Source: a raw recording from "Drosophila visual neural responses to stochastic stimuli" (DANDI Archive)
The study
The authors image neurons of the motion-detection circuit in the optic lobe of living fruit flies by two-photon microscopy during visual stimulation. They alter ion channel expression in single cell types to ask how the timing of excitatory and inhibitory inputs relates to the speed tuning of the direction-selective cells T4 (light edges) and T5 (dark edges).

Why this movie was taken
It is one recording of many, not chosen for what it shows. By its label (T4T5_GC6f_Mi4) it is a genetic control, with the driver for Mi4, an inhibitory input to T4, but no manipulation; the fly is female. T4 and T5 express GCaMP6f (brighter when calcium rises; 930 nm excitation). Left panel: fluorescence at fixed contrast. Right panel: dF/F against each pixel's 25th percentile in this clip, from -43.4% (black) to +420.9% (white), so no change is dark grey. The clip covers 0 to 59.69 s in 195 frames, about 0.31 s apart, each averaging 4 raw frames (the first 780 of 12762), assuming 13 Hz. Stimulus identity and times are not stored. Scale is unknown; orientation may be rotated or mirrored. Stored frames appear motion-corrected, so black margins or jumps can occur; stripes or uniform flicker are probably stray stimulus light. Images are smoothed by 1 px; bleaching is uncorrected.

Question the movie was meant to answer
Does the calcium signal of T4 and T5 change during the session, and if so where, when and how strongly?

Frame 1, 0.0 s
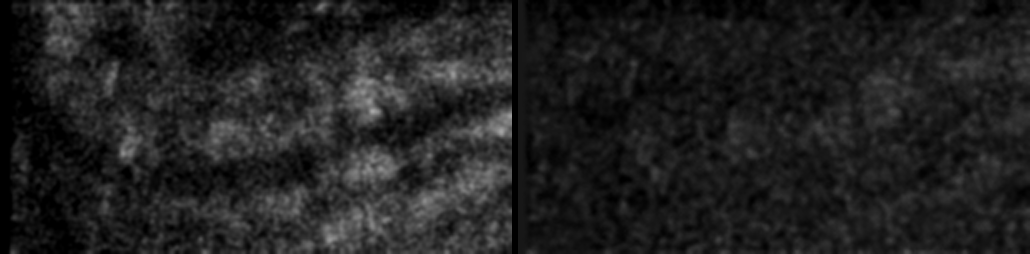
T4 and T5 axon terminals probably fill this view: the GCaMP6f signal lies in roughly parallel bands separated by dim gaps, as expected for the lobula plate, where other work shows four layers of terminals, each tuned to one of four cardinal directions. The brighter patches within a band are probably clusters of terminals, too coarse here to resolve as single cells.

T4 dendrites in the medulla compare inputs from neighbouring points of the eye. Fast excitation, chiefly from Mi1 and Tm3, is combined with delayed or offset inhibition from cells such as Mi4, so light edges moving one way drive the cell best. T5 makes a similar comparison for dark edges in the lobula. Depolarization then opens voltage-gated calcium channels, and GCaMP6f reports the calcium entry. Because this fly carries the Mi4 driver without a manipulation, it shows how the circuit responds with Mi4 timing presumably intact.

At this moment the terminals are close to rest. dF/F is nearly uniform and low, with only faint elevations in a few patches within the bands, so the banded fluorescence mostly reflects indicator density and resting calcium. Those faint patches could be weak activity, decay from earlier activity, or slight early bleaching; one frame cannot separate them.

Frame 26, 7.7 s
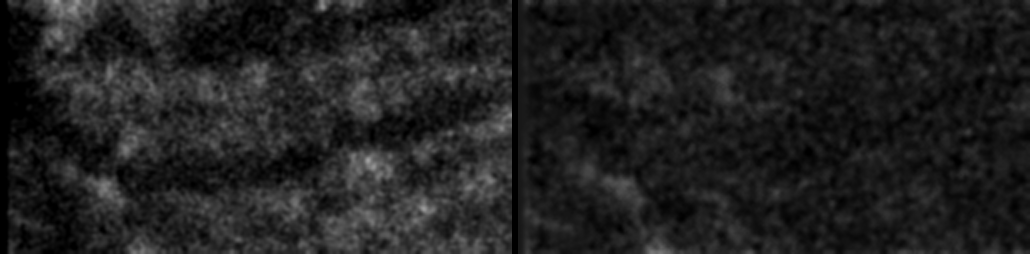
The T4 and T5 terminals begin with a brief, widespread rise, rest for several seconds, and then a few groups respond briefly. At 0.3 to 0.6 s all the bands brighten modestly, most toward their far ends, and settle by about 2 s. The unlabelled gaps between them hardly change, so this is probably calcium entry, perhaps evoked as the recording or stimulus began; bleaching would not start with a rise.

The clearest event follows at 6.8 s: GCaMP6f more than doubles in a group on the upper side of the curved band, toward its marginal end, and weakly in terminals beneath it. It is nearly gone one frame later, and at 7.4 s terminals further along the upper side are slightly raised instead. By 7.7 s a short string also rises where the lower band tapers toward the dim tissue margin. Because T4 and T5 terminals are retinotopic, such brief local rises could mean that only a few points of the eye are being driven. They could also be spontaneous, and slight movement could contribute to the marginal string.

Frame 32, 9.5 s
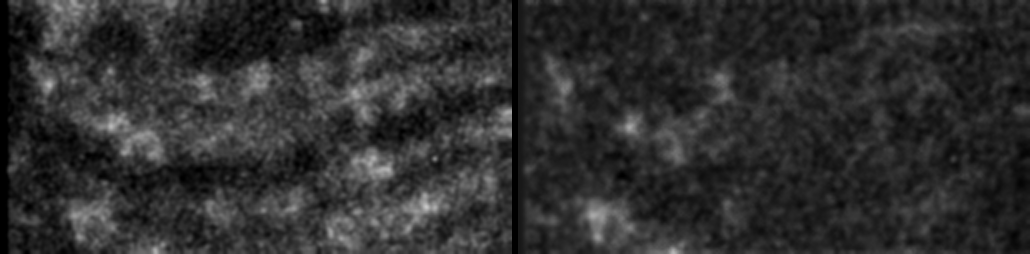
Several groups of T4 and T5 terminals now hold raised calcium, a clearer response than the faint rise at 7.7 s. That earlier string fades within about 0.3 s, so it was more likely slight tissue movement or a very brief event than the start of this response. From about 8.3 to 8.6 s, GCaMP6f climbs in clusters near the bands' tapering end, in the lower band and along the adjacent edge of the band above. These are strong by 8.9 s and still raised at 9.5 s, when another group near the tissue margin has joined.

GCaMP6f usually decays over a few hundred milliseconds, so this plateau suggests repeated or continuing calcium entry. Over the same seconds the unlabelled gaps and the whole field brighten gradually, so stray light from the display is probably rising. The clusters exceed this uniform lift, which stray light alone cannot explain. If the display is brightening, perhaps behind a moving light edge, T4 is the likelier responder. If the bands are separate layers, cells with different preferred directions may be active together.

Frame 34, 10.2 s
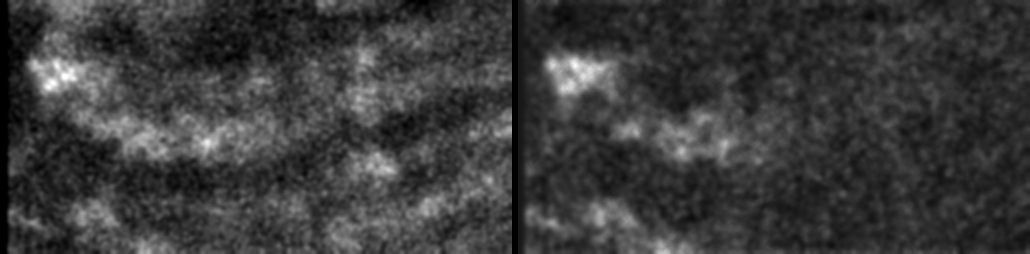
T4 and T5 terminals near the tissue margin are now responding strongly, and the active population is shifting rather than all rising together. The marginal group that was just joining at 9.5 s climbs over two successive frames to about three times above rest and widens inward. In the curved band, activity that began as separate clusters along its lower side extends away from the margin into neighbouring terminals by 10.2 s. Meanwhile the lower-band cluster nearest the margin has peaked and begins to weaken, and a small patch on the upper side of the curved band has largely faded.

This staggered recruitment and decay probably reflects different retinotopic positions being driven in turn, as a moving edge would do. The marginal group's steep rise fits summing calcium entry, or more terminals being recruited. The gaps between bands keep brightening, and the bands' far ends are lifted by about the same amount, so that wide change is stray light while the clusters are calcium. A growing lit area would fit a light edge crossing the display, which would favour T4. The motion direction and Mi4's role remain unknown.

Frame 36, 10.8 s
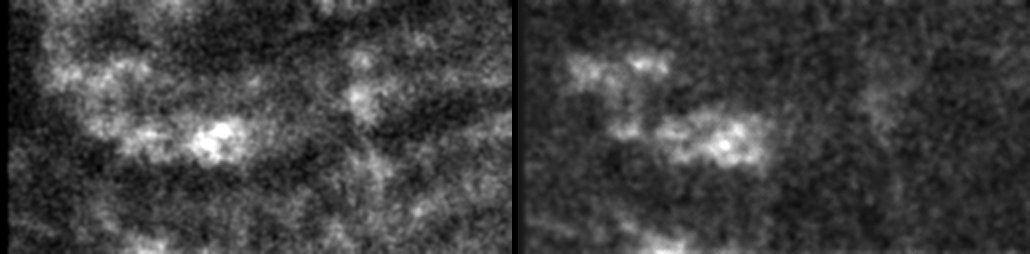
T4 and T5 activity is moving along the bands, away from the tissue margin: terminals nearest the margin lose calcium while those further in gain it. The marginal group is still strong at 10.5 s but clearly weaker by 10.8 s, as a neighbouring patch just inward appears and brightens. In the curved band, separate spots merge into a strong cluster whose inner end is now brightest. The lower band shows the same order, its cluster nearer the margin fading while the next one along stays high.

This shared order strengthens the case for an edge or pattern crossing neighbouring retinotopic positions. Each terminal group is probably driven briefly, then clears calcium as GCaMP6f decays. Tissue drift would not readily explain fading and brightening within the same band. If the bands are layers with different preferred directions, one simple motion should not drive them equally, so layer identity remains open. A faint rise much further along could be early recruitment or a focal shift.

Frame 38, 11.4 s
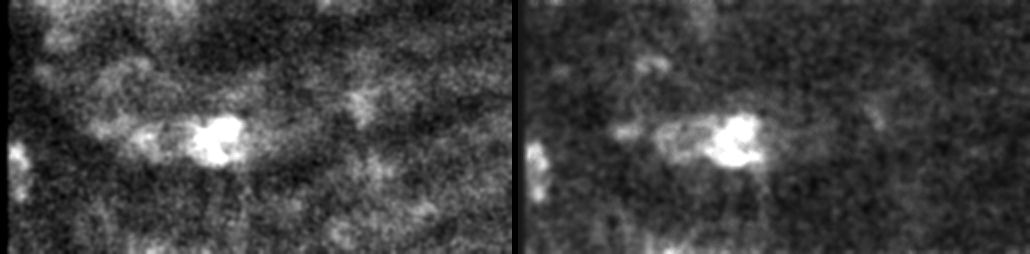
T4 and T5 activity is now concentrating in one terminal cluster on the lower side of the curved band rather than continuing to travel. GCaMP6f there climbs through 11.1 s to the top of the dF/F range by 11.4 s, and its inner boundary barely advances. Calcium entry is probably outpacing clearance in these terminals, through continued drive or synchronous firing of several cells, though the display limit hides the true peak.

Elsewhere calcium is mostly being cleared: the marginal group is close to baseline by 11.4 s, the patch just inward shrinks, and the lower-band cluster dims. The stray light in the gaps also levels off at about this time. The front may therefore stall because a light edge has finished crossing the display, rather than because the drive was not a moving edge.

A sharply bounded, two-lobed structure also brightens at the field's edge, outside the bands. It could be a separate active group, but raw fluorescence was dark there before, so tissue movement bringing labelled cells or neurites into view is equally plausible. A faint process below the strong cluster may be an active neurite.

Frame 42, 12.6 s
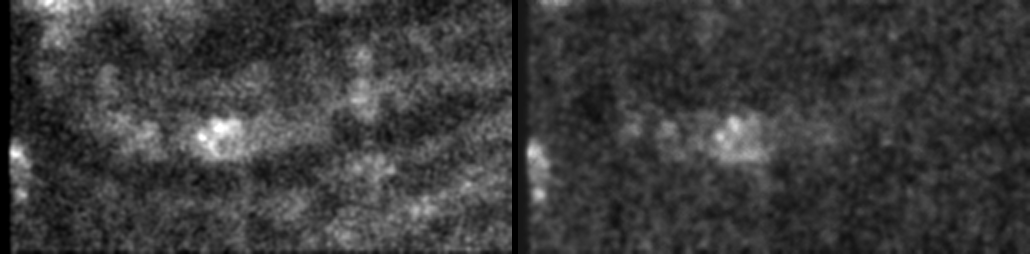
The strongly driven T4 and T5 terminals are now clearing their calcium, and the response is ending where it peaked rather than travelling further. The curved-band cluster stays at the top of the dF/F range through 11.7 s, breaks into separate bright spots by 12.0 s, then falls to a modest rise with two small peaks by 12.6 s. Drive has probably dropped, leaving pumps and buffers to remove calcium while GCaMP6f unbinds it. The remaining peaks may be individual boutons or small terminal groups that were loaded most.

The lower-band cluster returns to near baseline by about 12.3 s, and only a faint rise extends further along the curved band, so no strong new group takes over. The process below the main cluster fades alongside it, modestly supporting an active neurite, though movement or scattered light remains possible.

The structure at the field's edge stays bright while the terminals decay. This favours labelled tissue moved into view, although separate, sustained activity is not excluded.

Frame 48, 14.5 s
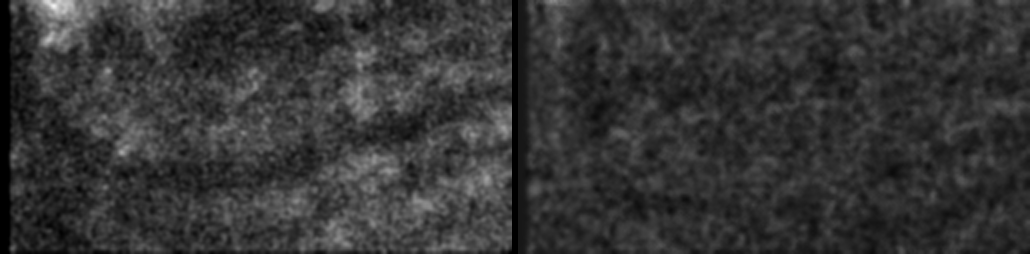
The T4 and T5 terminals finish clearing their calcium and return to rest, with no new group recruited. The curved-band cluster is weak by 12.9 s, barely above its surroundings at 13.2 s and at baseline from 13.5 s, so renewed strong drive is unlikely. From first rise to baseline the whole response lasted about 5 s, although individual groups were active for less. The bands remain visible in raw fluorescence, so this is loss of calcium signal rather than loss of the terminals from view.

Of the cluster's last small peaks, one persists at 12.9 s while another appears at a different spot. They could be single boutons with brief late calcium entry, but noise or slight movement could do the same, so my idea that they were simply the most heavily loaded terminals is weaker.

The structure at the field's edge outlasts the cluster, staying raised at 13.5 s and nearly gone by 13.8 s. Because it vanishes while the bands hold their layout, I was too quick to favour moved tissue; separate, longer activity is about as likely.

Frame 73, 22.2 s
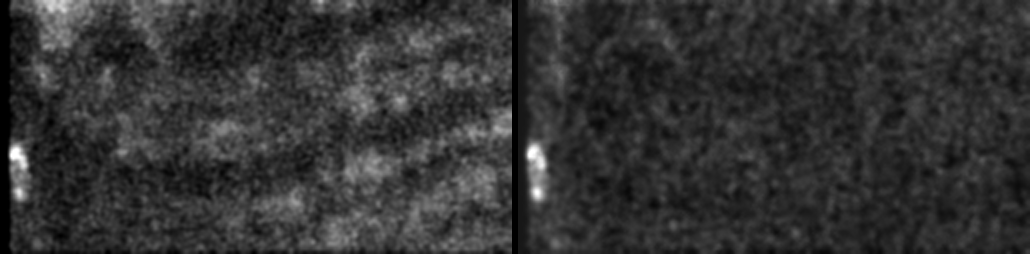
After a quiet stretch through about 17.8 s, a few T4 and T5 terminal groups respond again, more sparsely and weakly than before, and the stronger activity passes from one to the other. From 18.2 s GCaMP6f rises in a group well along an upper band, and by 18.5 s also in the curved band. The curved-band group roughly doubles by 19.7 s and is back near baseline by 20.9 s. The upper-band group holds a modest rise, then jumps to about three times its resting signal at 20.3 s, as a compact lower-band spot also brightens, and clears by 22.2 s.

Their different time courses suggest distinct local drive, perhaps different retinotopic positions or preferred directions, rather than whole-tissue movement. Stray light in the gaps is nearly steady, so a change in overall brightness is not what drives them. No wave links them, so this episode does not support the sweeping edge I proposed earlier. A spot at the field's lower boundary, bright from 18.8 to 20.3 s, could be another active terminal.

At 22.2 s a two-lobed structure beside the marginal tissue is intensely bright while the bands rest. It lies where the earlier edge structure did, and this recurrence uncoupled from the terminals could be independent calcium activity or tissue shifting into view.

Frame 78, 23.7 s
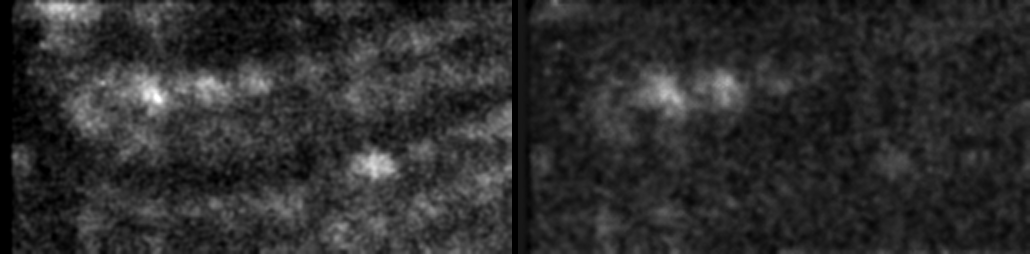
T4 and T5 terminals are beginning a new response on the upper side of the curved band, a different set from the lower-side cluster that dominated the first strong response. GCaMP6f there is modestly raised at 23.1 s, separates into two small clusters by 23.4 s, and is stronger and broader in both by 23.7 s, with a weaker third patch further along the same side. The two main clusters rise almost in step and show no clear travelling front. A lower-band patch far from the margin also brightens at 23.7 s, modestly in dF/F because its resting signal is already high.

The gaps between bands have been darkening since about 21 to 22 s, so the display is probably dimming. T5, which responds to moving dark edges, is therefore the likelier responder here, and a change from T4 to T5 drive, or to another preferred direction, could explain why different terminals are recruited.

The two-lobed structure fades between 22.5 and 23.1 s, before the terminals climb strongly. Its decay time is compatible with calcium clearance, but its lobes blur into a tapering streak, which fits tissue leaving focus at least as well. In the first episode it brightened when the terminals peaked; here it precedes them, so a fixed link is unlikely.

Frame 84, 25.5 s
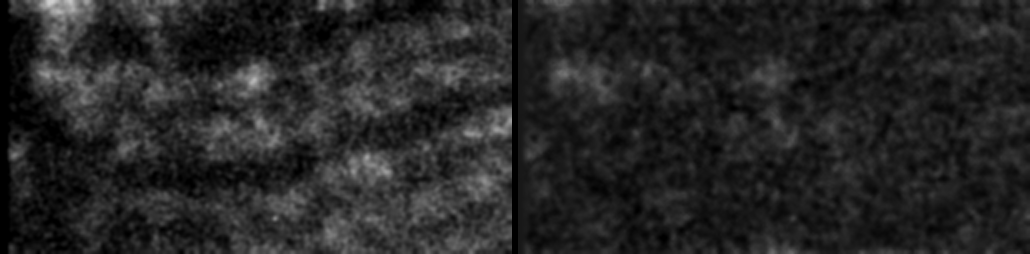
T4 and T5 activity on the upper side of the curved band peaks and then shifts inward, away from the margin, before calcium is cleared. The cluster nearest the margin is brightest at 24.0 s and fades first. Its inner neighbour leads by 24.6 s, and the third patch outlasts both, strongest near 25.2 s and still raised at 25.5 s. I said this response had no clear travelling front; its onset was nearly synchronous, but the later peaks and decay are staggered. The stray light keeps falling through these seconds, so successive retinotopic drive by a dark edge, mainly through T5, is a reasonable reading, though different clearance rates could contribute.

At 25.2 s, terminals beneath the third patch also show a modest rise, largely gone by 25.5 s. They lie on the band's lower side, within and just beyond the cluster that dominated the first strong response, and may belong to a neighbouring layer at a similar retinotopic position. A weak rise persisting toward the margin does not fit a single inward sweep. The distant lower-band patch loses most of its dF/F rise by 24.0 to 24.3 s, so its response was brief or partly movement.

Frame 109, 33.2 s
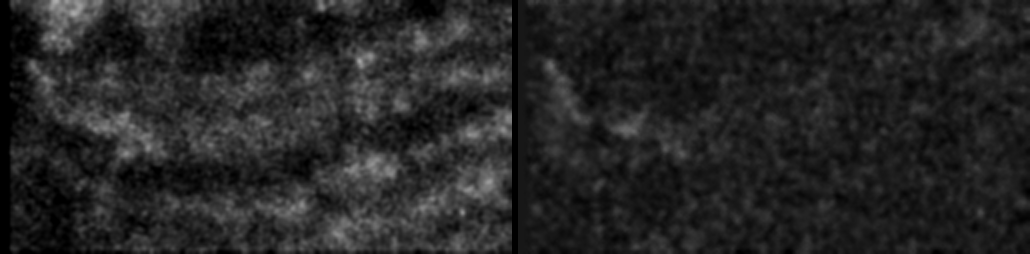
T4 and T5 terminals in the curved band respond again, then activity becomes weaker and lingers in other groups. The third patch, nearly cleared at 25.5 s, more than triples its signal at 26.5 s and is still raised at 26.8 s, along with the terminals beneath it. A separate group by the tissue margin is also raised, so two distant retinotopic positions are probably driven together rather than by one sweep. The inner terminals are back near rest by 28.0 s, whereas the marginal group stays modestly raised until about 32 s, which suggests continued weak drive or a small lasting shift in focus there.

From 28.6 to 29.2 s a group in a lower band far from the margin flares briefly, showing that the distant terminals can respond too. At 29.5 s a small arc on the curved band's lower side brightens modestly; it is near baseline at 30.8 s. The two-lobed structure beside the margin is visible from about 27.4 to 31.7 s, again out of step with the strong terminal response. Its recurrence suggests a persistent structure, but not whether calcium or focus changes.

At 33.2 s a thin rise traces the tissue margin and the band's lower side, as the gaps begin to brighten again. Weak terminal activity is likely, though this edge-following shape also fits a slight tissue shift.

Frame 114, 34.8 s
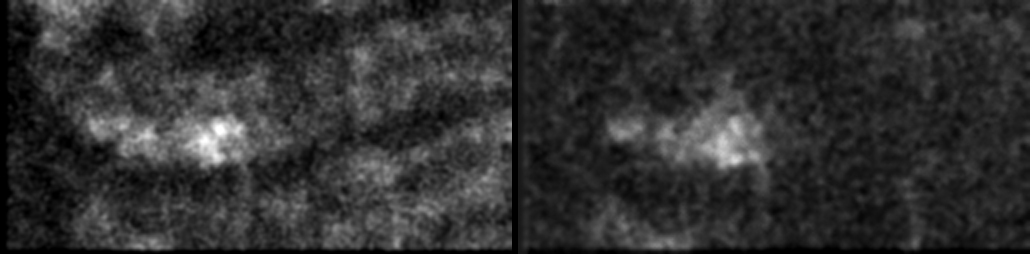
T4 and T5 terminals in the curved band are building a strong new response, which starts weak and spread out and then concentrates in one inner cluster. GCaMP6f rises faintly along a broad stretch of the lower side by 33.8 s, gains small spots at 34.2 s and climbs most steeply between 34.5 and 34.8 s. More cells have probably joined, or fire closely enough for calcium to sum. The group nearer the margin stays only moderately raised, so drive is strongest at the inner retinotopic position. These are the terminals of the first strong response, and again the gaps brighten as they respond. Rising display light, perhaps a light edge driving T4, is therefore a plausible common cause.

The thin marginal rise fades within about 0.6 s, but the patch on the band's lower side persists and joins this response, so it was probably early terminal activity.

A distant upper-band group responds from 33.5 to 34.2 s and fades before the main cluster peaks, while lower-band patches near the margin stay raised, suggesting separate local drive. A faint process again extends below the strong cluster, strengthening the case for an active neurite.

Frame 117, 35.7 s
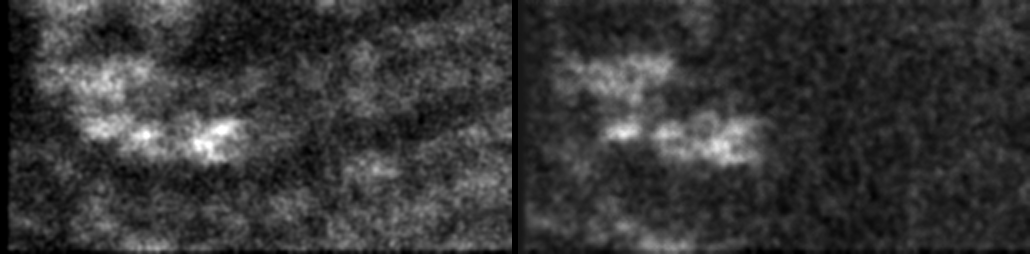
A second set of T4 and T5 terminals joins in while the first stays active. The inner cluster of the curved band holds high calcium from 34.8 to 35.7 s, which suggests drive is roughly balancing clearance. The group nearer the margin keeps climbing, so drive is no longer so concentrated at the inner position. Above it, across a dimmer gap, a broad strip is near rest at 35.1 s, faint at 35.4 s and clearly raised along its length by 35.7 s. Its inner end leads its marginal end, so activity is probably spreading toward the margin, opposite to the order of the first strong response.

The strip overlies the marginal group and inward patch that were active then. It may be a neighbouring layer with another preferred direction, though the layer boundary remains uncertain. Raw fluorescence rises there too while the adjacent clusters stay in place, making tissue shift less likely. The lower-band patches remain modestly raised, while the far bands are mostly quiet.

The faint process below the main cluster is gone by 35.1 s although the cluster stays strong, so my case for an active neurite is weaker than I said.

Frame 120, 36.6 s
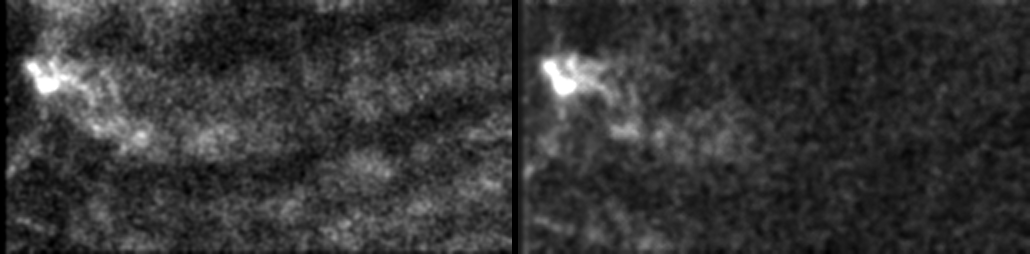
T4 and T5 activity is leaving the inner terminals and concentrating at the margin. The inner cluster of the curved band loses most of its GCaMP6f signal from 35.7 to 36.6 s, so drive there has probably dropped and calcium is being cleared; the group nearer the margin fades more slowly. Meanwhile the strip's marginal end brightens through 36.3 s as its inner end dims. Activity therefore continues toward the margin, opposite to the inward shift of the first strong response, which could reflect motion across retinotopic positions in another direction.

By 36.6 s a compact two-lobed body at that end reaches the dF/F limit. It occupies the place of the marginal terminal group that peaked at 10.2 s, not that of the separate two-lobed structure seen at the field's edge. It is therefore probably the same marginal group driven again, last in the sequence. Fine strands run from it toward the curved band, as neurites joining the two would, and weaken my reading of the strip as a separate layer. Its sudden rise fits calcium entry, but thin streaks appearing nearby outside the bands mean that a small focus shift may add to it.

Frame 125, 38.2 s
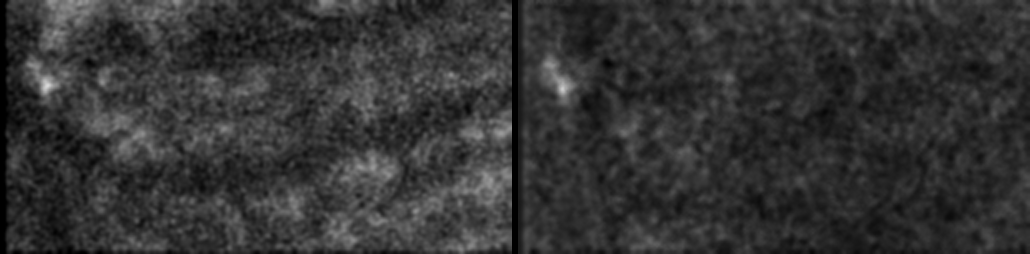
The T4 and T5 terminals are returning to rest, and the marginal group that peaked last also clears last. The curved-band group nearer the margin fades gradually and is only slightly above baseline by 38.2 s, with no new group recruited, so drive has probably ended and residual calcium is being cleared. The bright, two-lobed marginal body stays at the dF/F limit through 37.2 s, then dims to a weak remnant by 38.2 s. The gaps have stopped brightening by about 37.5 s, so the end of the response roughly matches the end of the change in display light.

The strands running from the body toward the band fade first, mostly gone by 37.5 s. A thin process leading from its lower lobe out toward the field's edge is clearest at 36.9 to 37.2 s and then fades too. This order fits faster calcium clearance in thin neurites, with their high surface-to-volume ratio, than in a thicker cluster of terminals. The body fades almost in place while the bands hold their layout, which favours calcium over a focus shift, though its lobes blur together at 37.8 s, so movement may contribute.

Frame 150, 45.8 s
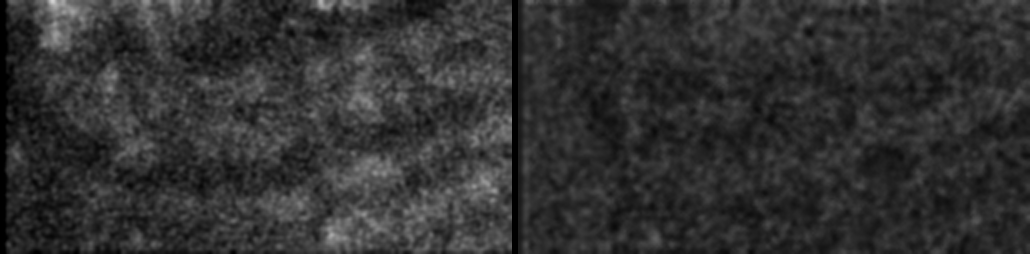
Most T4 and T5 terminals stay at rest through this interval, with only a few brief, isolated responses. The faint rise left in the curved band at 38.2 s is gone by 39.4 s, and so is the last streak at the marginal group. From 41.8 to 42.8 s a compact spot in the lower band brightens, nearly doubling at its peak. At 44.9 to 45.2 s a small group further along a lower band does the same, with a small upper-band group at 45.2 s. Each stays local and does not spread, so a few terminals probably receive brief drive or fire spontaneously.

The bands keep their layout and similar brightness in raw fluorescence, so the labelled terminals are still in view and bleaching is not obvious. The stray light is high and nearly steady until about 46 s. Steady light without strong responses fits cells that need moving or changing contrast rather than brightness itself; in other work, T4 responds to moving brightness increments and T5 to decrements (PMC5582866). The marginal terminals look dim again, as expected at low resting calcium.

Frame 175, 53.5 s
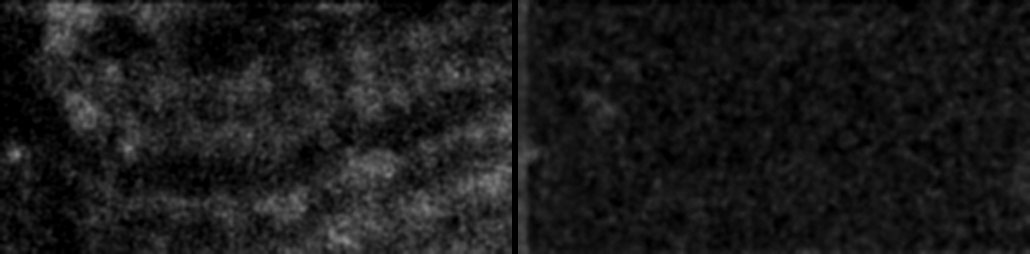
T4 and T5 terminals respond again after the quiet stretch, first along the upper side of the curved band and then at the margin, before clearing their calcium. They are near rest at 47.1 s. At 47.7 s a length of the upper side rises together, and by 48.0 to 48.3 s GCaMP6f is concentrated in a compact cluster near its marginal end with a weaker tail running inward, and modestly in a separate lower-band group. Terminals closer to the margin then take over, peaking at 48.9 s and, at the margin itself, at 49.5 s. This fits successive retinotopic drive toward the margin. The active terminals are those of the 23.1 to 25.5 s response, but the order of recruitment is reversed. The marginal rise is faint by 51.1 s and essentially gone by 52.3 s.

The light in the gaps falls from about 47 to 50 s, spanning this response as it did the earlier one, so the display is probably dimming. A dark edge driving mainly T5, and moving the other way from the first, would explain both the shared terminals and the reversed order.

A small oval patch at the curved band's marginal end is weakly raised at 53.5 s, perhaps early recruitment or slight movement.

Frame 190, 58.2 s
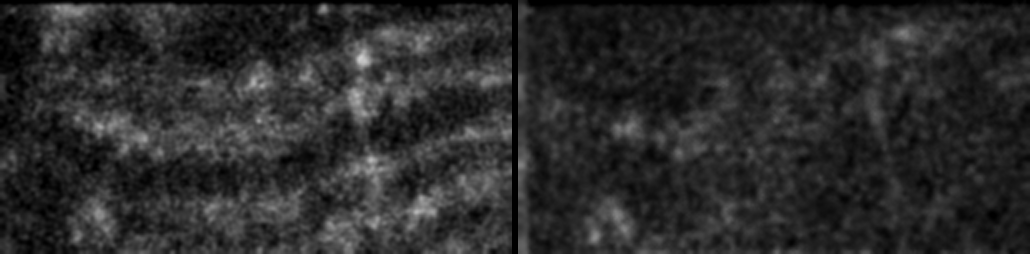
The T4 and T5 terminals stay near rest until about 57 s; after that a new response probably begins, weakly, in the terminals of the two strong responses. The oval patch at the curved band's marginal end fades without spreading, so it was not the early recruitment I suggested. From 57.2 to 57.5 s GCaMP6f rises in an oval lower-band group near the margin and faintly along the lower side of the curved band. By 58.2 s the oval group has more than doubled, and the outer part of the curved band has roughly doubled. The first strong response also began in this lower-band group.

The gaps brighten steadily over the same second, so returning display light is the likely source of that uniform lift and, as before, a light edge driving T4 is plausible.

Thin streaks near the margin at 57.2 s could be a slight tissue shift. A chain of bright spots with a fine process crosses several bands at 58.2 s. It may be T4 or T5 axons passing between layers, since a similar chain stood out during the first strong response. The far bands otherwise keep their layout, so a large change of focal plane is unlikely.

